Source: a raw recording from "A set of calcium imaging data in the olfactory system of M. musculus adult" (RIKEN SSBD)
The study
In vivo two-photon GCaMP imaging at several levels of the adult mouse olfactory system, comparing activity during nasal airflow (natural breathing, artificial sniffing or continuous flow) and during odors at several dilutions.

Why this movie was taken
It is one recording of a concentration series with amyl acetate and ethyl hexanoate; the file name suggests this is the blank (no-odor) trial. A living, tracheotomized mouse is imaged in the olfactory bulb; the signal is inferred to come from mitral/tufted cell dendrites in glomeruli. Indicator: GCaMP3 (brighter when calcium rises). Artificial sniffing, one cycle per 0.6 s (inferred). Both panels show the same 509 x 24 µm strip, 0.66 µm per pixel, enlarged 3x. Top: gray fluorescence, fixed contrast, lightly smoothed. Bottom: dF/F against the mean of 48-53 s, 4 µm blur: black no change, red +30%, yellow +80%, white +150% or more, blue -25%, cyan -50%. 207 frames, 0.106 s apart, each the mean of 3 scans, covering 48.0-69.8 s of a 73 s recording. No stimulus or breathing trace; odor onset in the odor trials is inferred at about 55 s. No motion or bleaching correction, so drift can mimic change.

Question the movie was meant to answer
What does the calcium signal do, where and when, in a trial without odor under artificial sniffing?

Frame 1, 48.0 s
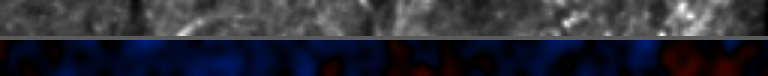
The strip crosses the input layer of the olfactory bulb, where sensory axons from the nose meet the apical dendrites of mitral and tufted cells in glomeruli. At 509 µm long it probably crosses several glomeruli, though their borders are hard to draw in so narrow a band. Each glomerulus collects axons from neurons sharing one odorant receptor, and their glutamate depolarizes the dendrites. Calcium then enters and GCaMP3 brightens, while periglomerular and short-axon cells restrain the response. Olfactory sensory neurons are also known to respond to airflow pressure, so sniffing clean air can drive some glomeruli. With the tracheotomy separating nasal flow from breathing, this presumed blank trial asks what airflow and spontaneous activity do without odor.

At 48.0 s the dendrites seem to be in an ordinary resting state. GCaMP3 shows mottled neuropil, one curved process and dark gaps that may be vessels, with the brightest tissue in a cluster near one end; that brightness could reflect indicator level as much as calcium. Much of the strip sits slightly below its 48–53 s mean, while the bright cluster and a few mid-strip patches sit modestly above it. This could be a moment between sniff-driven rises, but one frame cannot separate that from noise or small tissue movement.

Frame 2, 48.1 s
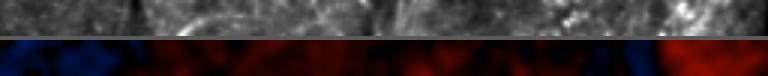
Dendrites at the bright-cluster end have probably just taken in calcium together. Within about 0.1 s, GCaMP3 there goes from patchy and near its mean to a nearly uniform rise averaging about 12%. The rise fills about 70 µm up to the strip's end and stops abruptly at neighbouring tissue that stays slightly below its mean. That width and sharp border fit part of one glomerulus, where mitral and tufted tufts share sensory input and are coupled to one another, so they tend to rise together. In this mouse's odor trials the same stretch also brightens or dims as a block with this border, which supports a functional unit.

Mid-strip neuropil moves only from slightly below to slightly above its mean, while the far end stays low, so the response is uneven across the strip. The cluster brightens without an obvious sideways shift, which favours calcium over movement, though a small focus change remains possible. Airflow-driven sensory input is a plausible cause, but spontaneous activity could look the same; a sniff-driven rise should recur about every 0.6 s.

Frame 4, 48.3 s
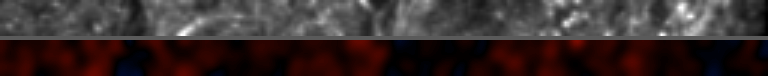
The brief rise at the bright-cluster end is already over, as expected if the dendrites clear calcium between sniffs. GCaMP3 there falls from about 12% above its mean to about its mean in some 0.2 s, with most of the drop in the last 0.1 s. Purified GCaMP3 releases calcium with a half-time near 0.13 s at body temperature (off-rate 5.3 per second, PMC4630588), so the indicator could follow this fall if the dendrites clear calcium quickly. The fall therefore does not by itself point to movement, although a small focus change from breathing or blood pulsation is still possible.

The other tissue does not follow in step. Neuropil around the curved process brightens modestly and then partly fades, while the far end climbs from below its mean to slightly above it only as the cluster drops. Glomeruli driven at different moments of the sniff would produce this order, as could tissue tilting slightly through the focal plane. No sustained, glomerulus-confined response is established yet; recurrence at the 0.6 s sniff period remains a useful test.

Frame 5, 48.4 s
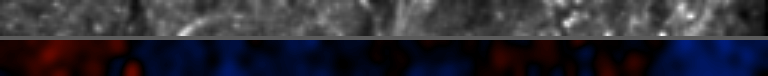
The bright-cluster end keeps losing GCaMP3 signal, from about its mean to about 7–8% below it in 0.1 s, as its dendrites probably go on clearing calcium. Below the mean need not indicate active inhibition, since the 48–53 s average would include any recurring rises. The decline from the 48.1 s peak has now lasted about 0.3 s, which GCaMP3 can follow, so calcium removal after a brief input is a sufficient explanation.

The dimmed zone covers about the same 70–75 µm that brightened together earlier, with a similar abrupt border. That repeat suggests a real anatomical unit, perhaps one glomerulus; tissue shifting in depth would have to move as a block along the same line.

Dendrites at the opposite end stay modestly above their mean out to near the dark gap, while neuropil beyond it, including the curved process, slips slightly below. Glomeruli driven at different sniff phases could do this, as could tissue tilt; recurrence every 0.6 s would make a sniff-locked driver more likely.

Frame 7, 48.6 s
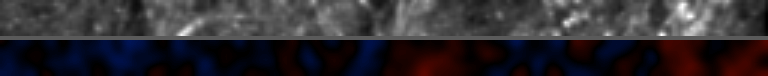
Dendrites at the bright-cluster end are starting a second rise. Their GCaMP3 signal sits about 7–9% below its mean at 48.4–48.5 s, when most of the strip is low, then climbs to about 5% above it within 0.1 s. The first rise appeared about 0.5 s earlier, close to the inferred 0.6 s sniff cycle, so sniff-driven sensory input becomes more plausible, though two rises do not make a rhythm.

The rise is patchier this time: both flanks of the zone brighten while its middle only returns to its mean. Dendrites of one glomerulus caught partway through their rise could look like this, as could a slight change of focus. Mid-strip neuropil just beyond the dark gap brightens in the same frame, whereas the tissue around the curved process is still slightly below its mean and the opposite end has slipped there too. The parts of the strip are again out of step.

Recurrence alone will not settle the cause, because a regular movement could recur too. A steady lock to 0.6 s, rises quicker than falls, and timing that changes at glomerular borders would together favour calcium.

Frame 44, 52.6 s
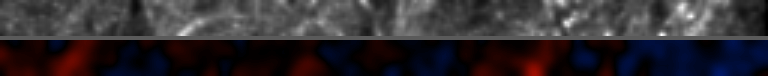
Over these four seconds, the mitral and tufted dendrites show no lasting change but a steady rhythm near the sniff period, probably calcium following each artificial sniff. The neuropil, curved process and bright cluster keep similar brightness, and no glomerulus holds a sustained GCaMP3 rise.

The cycle lasts 0.60 s. The bright-cluster end is about 9% below its mean at 52.1 s, peaks about 11% above it at 52.3 s, and is slightly below again by 52.6 s. Mid-strip neuropil peaks about 0.05 s later, and the opposite end about 0.25 s later, so it is dim at 52.3 s and bright at 52.6 s. The delay is nearly constant within each of these stretches and changes at their borders. Those are the borders that separate responding territories in this mouse's odor trials, as expected for glomeruli with their own sniff phases.

Averaged over these cycles, the cluster rises in about 0.24 s and falls in about 0.36 s, which GCaMP3 can follow. Sideways movement at this rhythm is less than 0.1 µm. A small change of focus may contribute, but airflow-driven input is now the better explanation.

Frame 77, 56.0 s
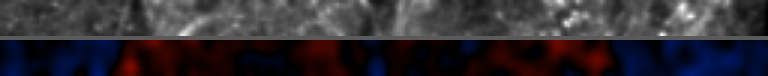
The mitral and tufted dendrites pass the time when odor would probably arrive (about 55 s) without a new sustained calcium rise. The neuropil, curved process and bright cluster keep their arrangement, and no glomerulus holds GCaMP3 well above its mean, as expected if no odor recruits extra sensory input.

The 0.6 s cycle continues. From 55.4 to 55.7 s mid-strip neuropil drops from about 7% above its mean to about 7% below, then recovers by 55.9 s. The bright-cluster end reaches its low, about 15% below, some 0.1 s earlier. Its rhythm remains the same size and still rises faster than it falls, as airflow-driven calcium would.

What changes is the level around which the bright-cluster end swings. From about 55.2 s its cycle average drops roughly 5% below its mean, against a spread of only about 2% in the earlier cycles, so the latest peak barely passes the mean. The opposite end also never exceeds its own mean in the last cycle. Slight focus drift, less background input or more inhibition from local interneurons could explain the cluster's drop; so few cycles cannot show whether it will last.

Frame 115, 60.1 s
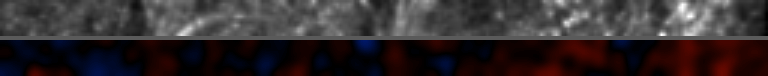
One territory of mitral and tufted dendrites shows a modest, passing rise, so this interval is not completely flat. The stretch with scattered bright puncta, next to the bright cluster, climbs from about 56.5 s. It averages about 6% above its mean near 58 s and stays above it through two full cycles before fading by about 59.3 s. Meanwhile the bright-cluster end swings around a level 2–5% below its mean. In this mouse's amyl acetate trial the same punctate stretch rises about 40% while the bright cluster is suppressed. A trace of leftover odor could therefore give a faint copy of that pattern, and incomplete odor clearance is known in similar recordings (PMC6597857). Spontaneous input or slow focus drift could also do it.

The 0.6 s cycle persists in the same order. GCaMP3 at the bright-cluster end falls from about 3% above its mean at 59.4 s to about 15% below at 59.9 s, then reaches about 6% above by 60.1 s. Mid-strip neuropil follows slightly later, and the opposite end is brightest near the cluster's low. The rise is quicker than the fall, as in earlier cycles, which suits airflow-driven calcium.

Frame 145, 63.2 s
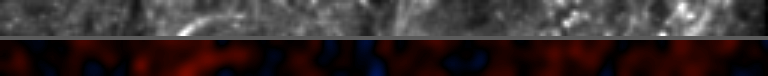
The mitral and tufted dendrites still show no large sustained calcium rise some eight seconds after the presumed odor time. The punctate stretch brightens once more, to about 9% above its mean at 60.2–60.3 s, and stays at or above its mean for roughly one cycle before returning to it by about 61 s. The bright-cluster end recovers its usual level by about 62.4 s. The opposed slow shifts of these two neighbours therefore end here, which suits a passing change in input or inhibition, or slow focus drift that reversed.

The 0.6 s cycle continues in the same order. GCaMP3 around the curved process falls from about 6% above its mean at 62.6 s to 6–8% below by 62.8–62.9 s, and is about 10% above at 63.1 s. The cluster recovers about 0.1 s earlier. Averaged over this interval, both rise faster than they fall, more clearly at the cluster (about 0.24 s up, 0.36 s down).

At 63.1–63.2 s the peak follows the curved process itself, as calcium in that dendrite would, though the process coming slightly into focus would look the same. The opposite end changes timing at the dark gap, a border that also bounds odor responses in this mouse, so separate glomeruli driven at different sniff phases are the likelier reason.

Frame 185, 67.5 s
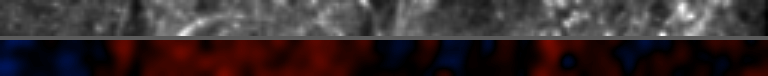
The mitral and tufted dendrites remain in much the same no-odor state more than twelve seconds after the presumed odor time. The neuropil, curved process and bright cluster keep their arrangement, and no glomerulus holds GCaMP3 clearly above its mean through a whole cycle. The bright-cluster end swings around a level about 3% above its mean from roughly 64 to 66.5 s, a small shift that drift or slightly more input could explain.

The 0.6 s cycle keeps its order and size. The bright-cluster end goes from about 9% below its mean at 67.0 s to about 12% above at 67.3 s, and is back near the mean by 67.5 s. Mid-strip neuropil peaks in the following frame and is still about 8% up at 67.5 s, while the opposite end is slightly low. Airflow-driven input at this slow rate need not adapt, so a steady amplitude is no surprise. In this mouse's amyl acetate trial, the cluster's rhythm shrinks by half during odor while the mid-strip rhythm changes less. Movement alone would not explain that.

The mid-strip tissue rises together over about 145 µm between two dark gaps. A mouse glomerulus has a median effective diameter near 78 µm (PMC12686850), and a strong ethyl hexanoate trial splits this stretch into two parts. It therefore probably holds more than one glomerulus responding at the same sniff phase.

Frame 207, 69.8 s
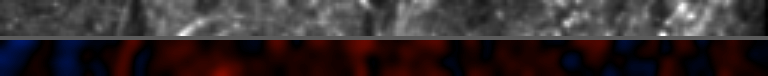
The mitral and tufted dendrites finish the recording in the same no-odor state, with the neuropil, curved process and bright cluster unchanged and no glomerulus holding GCaMP3 clearly above its mean through a cycle.

The last 0.6 s cycle keeps the established order. GCaMP3 at the bright-cluster end is about 10% below its mean at 69.4–69.5 s, about 10% above at 69.7 s, and back near the mean by 69.8 s. That last drop, about 8% in one frame, is within what calcium signals do here: odor-driven glomeruli in this strip lose up to 20% between sniffs in the same time. The tissue just past the second dark gap brightens with the cluster at 69.6 s, while neuropil around the curved process is still low and follows 0.1 s later, so each territory keeps its own timing to the end.

Overall, this presumed blank trial shows a persistent rhythm at the sniff period, best explained by airflow-driven input reaching glomeruli at different phases, and no strong, sustained response. A little movement may be mixed in; a calcium-insensitive marker and an airflow trace would measure how much.

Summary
In a glomerulus, sensory axons release glutamate onto mitral and tufted dendrites, calcium enters, and GCaMP3 brightens. Local interneurons restrain this input, and sensory neurons are known to respond to airflow as well as odor (PMC13116878).

Here the neuropil, the curved process and the bright cluster keep their arrangement from 48.0 to 69.8 s, and no glomerulus holds a strong calcium response. Instead, GCaMP3 follows a steady rhythm of 0.60 s. The bright-cluster end swings about 10–12% either side of its mean. Mid-strip neuropil swings about 7% and follows some 0.05 s later, and the opposite end swings 3–4% and follows some 0.25 s later. Timing is nearly constant within each stretch and changes at borders that also bound odor responses in this mouse.

Slower, smaller shifts ride on this rhythm. From about 55.2 s the cluster's level drops roughly 5%, recovers by about 62.4 s, and then runs about 3% high until about 66.5 s. Its punctate neighbour rises about 6% near 58 s and briefly again near 60.2 s. The rhythm hardly changes in size.

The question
Mostly answered. Without odor, calcium probably rises and falls with each artificial sniff, with a different phase in different glomeruli, and no strong, sustained response follows 55 s.

Several findings favour calcium over movement. The cluster rises in 0.24 s and falls in 0.36 s, which GCaMP3 can follow (half-time near 0.13 s at body temperature, PMC4630588). Sideways movement at this rhythm is under 0.1 µm. In odor trials the rhythm grows or shrinks territory by territory, for example halving in the cluster during amyl acetate. A small focus change may still contribute, since the tissue pattern differs slightly between peaks and troughs. Without a sniff trace, locking to airflow is inferred from the period.

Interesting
1. Soon after presumed odor onset, the punctate territory rises modestly while the bright cluster dims. In the amyl acetate trial these two respond in the same directions, but far more strongly. Leftover odor with inhibition between glomeruli could cause this, and incomplete odor clearance is known in similar recordings (PMC6597857). Slow focus drift or chance could too. Blanks taken before any odor, plus a calcium-insensitive marker, would test it.

2. Activity is staggered along the strip, and in the four odor trials opened the delays before odor are similar. Glomeruli therefore probably have stable preferred sniff phases when only air flows. Whether this comes from sensory neurons or from bulb circuits is unknown. Changing sniff rate, stopping airflow and blocking glutamate receptors would separate them.

3. Before odor, the period is 0.598–0.599 s here and in the four odor trials to within about 0.001 s. That constancy suits the sniff pump and argues against a heartbeat made to look slow by sampling, or the mouse's own breathing. Airflow, breathing and heartbeat traces would confirm it.

